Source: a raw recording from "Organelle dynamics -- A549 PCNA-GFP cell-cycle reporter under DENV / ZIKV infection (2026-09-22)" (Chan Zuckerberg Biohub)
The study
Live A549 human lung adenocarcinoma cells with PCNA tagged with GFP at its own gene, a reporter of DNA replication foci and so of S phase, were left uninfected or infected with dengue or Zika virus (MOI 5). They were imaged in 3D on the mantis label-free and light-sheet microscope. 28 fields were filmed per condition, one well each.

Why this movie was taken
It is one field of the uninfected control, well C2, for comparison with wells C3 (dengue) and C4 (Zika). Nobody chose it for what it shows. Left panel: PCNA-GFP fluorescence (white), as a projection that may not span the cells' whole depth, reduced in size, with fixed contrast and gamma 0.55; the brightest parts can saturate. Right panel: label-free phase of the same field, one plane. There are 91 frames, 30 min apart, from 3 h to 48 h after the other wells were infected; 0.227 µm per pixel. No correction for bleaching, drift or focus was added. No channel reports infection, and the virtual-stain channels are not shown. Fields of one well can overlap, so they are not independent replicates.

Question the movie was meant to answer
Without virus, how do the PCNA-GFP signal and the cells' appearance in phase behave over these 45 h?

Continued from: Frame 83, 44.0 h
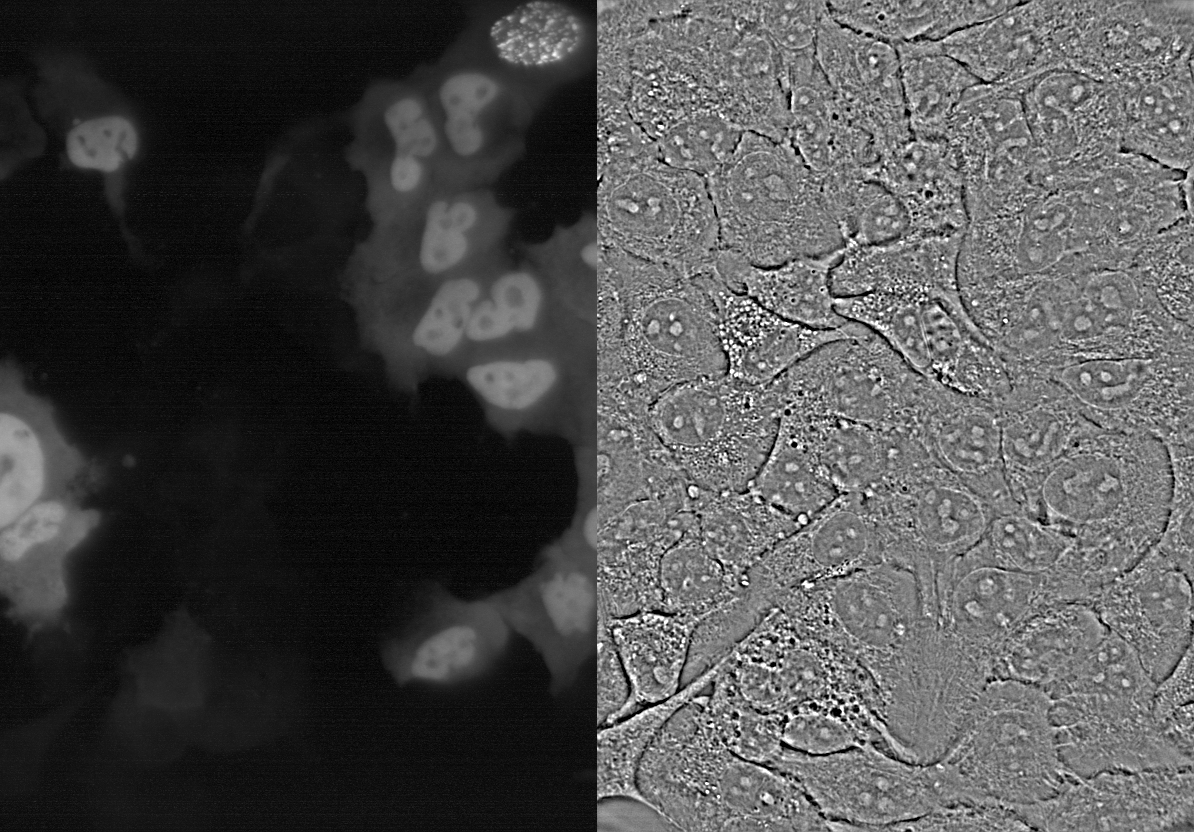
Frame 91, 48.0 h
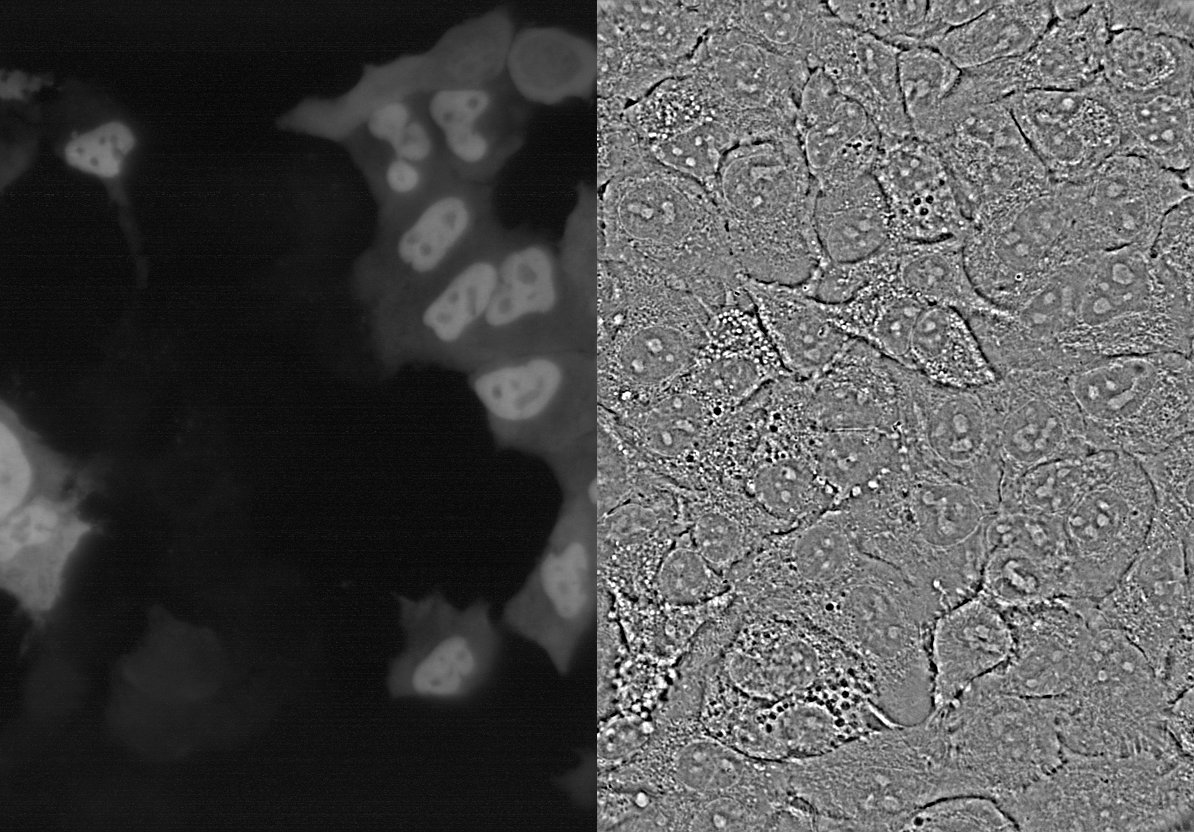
The topmost cell finishes replicating its DNA and divides. Its foci thin to a few spots at 45.0 h and its nucleus is smooth from 45.5 to 46.5 h. At 47.0 h PCNA fills the cell around a dark band, probably the metaphase plate, and at 47.5 h it lies in two daughters. By 48.0 h one shows a faint nucleus and the other a long protrusion. G2 was about 1.5 to 2 h and S phase about 16 h. If it is one cell since 9.0 to 9.5 h, its 38 h cycle was stretched mainly by its G1.

The central daughters remain in G1, without foci after 10 to 12 h, and the kidney-shaped cell's daughters after 15.5 h, twice their mother's G1. One lobed nucleus becomes an almost smooth oval by 45.5 h, so its lobing was reversible deformation. The uppermost daughter's knob alternately narrows and broadens its contact with the nucleus, joining it widely at 45.0 h and looking separate only at 48.0 h. A lobe on a narrow neck is at least as likely as a micronucleus.

A GFP-poor cell rounds with aligned chromosomes at 45.5 h, then flattens. Another at lower left rounds at 44.5 h and becomes two bodies by 45.0 h, so it divides; one still looks granular at 48.0 h. The bright left-margin nucleus is still smooth at 20 h.

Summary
Uninfected A549 cells keep cycling, and PCNA reports each step: diffuse in G1, loaded at replication foci in S, released in G2, dispersed when the nuclear envelope breaks down, then re-imported by daughters. At 3.0 h at least six nuclei were replicating. Most finished and divided between 5.5 and 11 h, leaving mainly focus-free G1 nuclei at 9.5 h. Daughters entered S from 13.5 to 20.5 h, and the topmost cell at 29.5 h. If identities hold, G1 varied most (about 7.5 to 20 h, and 7.5 against 14 h in one pair of sisters), whereas most timed S phases took 12.5 to 17 h, with separate foci coarsening and vanishing only in the last few hours. G2 usually took 1 to 4 h. A second round of divisions came mainly at 32 to 38 h, giving cycles of about 25 to 32 h; the oval cell, already in G1 at 3.0 h, took over 33 h and the topmost cell about 38 h. GFP-poor cells also divided, probably because their PCNA is poorly tagged. The sheet closed its gap, and at 48.0 h no tagged nucleus showed clear foci.

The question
The movie answers it clearly for this field, but only partly for the control well. Without virus, nuclear PCNA-GFP alternates between focal and diffuse states and falls transiently at mitosis: replicating at 3.0 h, G1 at 9.5 h, replicating again at 23.0 and 32.0 h, focus-free at 48.0 h. In phase, cells round, divide, respread and form a denser sheet. Granular cells, vacuoles and lobed nuclei also occur, here and in two other fields of this well, so none of these alone indicates infection. Some blebbed, granular clumps proved to be cells dividing; death was possible but not shown. About a dozen tagged cells at a time, saturation, border crossings and many GFP-poor cells limit rates and lineages. Viral effects cannot be judged without C3 and C4.

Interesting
1. The bright left-margin nucleus lost its foci by 28.0 h and stayed smooth for 20 h, whereas other cells divided within hours. Its PCNA signal fell about 40% between 33 and 38 h and then held, while other nuclei measured between 32.5 and 35 h stayed steady, which hints at leaving the cycle: PCNA loss marks exit in other cell types, though not in confluent HeLa (PMC5464964). This could be G2 arrest after replication stress, or a tetraploid G1 entered without mitosis, as p21 drives after G2 damage elsewhere (PMC12316910). The long delay is fairly certain, its cause is not. DNA content, cyclin B1, p21 and γH2AX would separate these.

2. Both uppermost daughters born near 38 h re-formed two-lobed nuclei, and in one the lower lobe rounded into a knob about 6 µm across. It rejoined the nucleus broadly at 45.0 h and looked separate only at 48.0 h, so it may be a lobe on a thin neck or a large micronucleus. A segregation fault is a moderately confident guess. A 3D DNA stain with lamin B1 and centromere labels would test it.

3. Tagged cells were partly in step, and all lacked clear foci at 48.0 h, including two daughters 15.5 h old whose mother's G1 took 7.5 h. Two other fields of this well still had replicating nuclei then, so the well had not stopped. Close relatives sharing cycle timing, or local crowding lengthening G1, would fit; confidence in either is low. Lineage tracking, longer filming and different seeding densities would distinguish them.

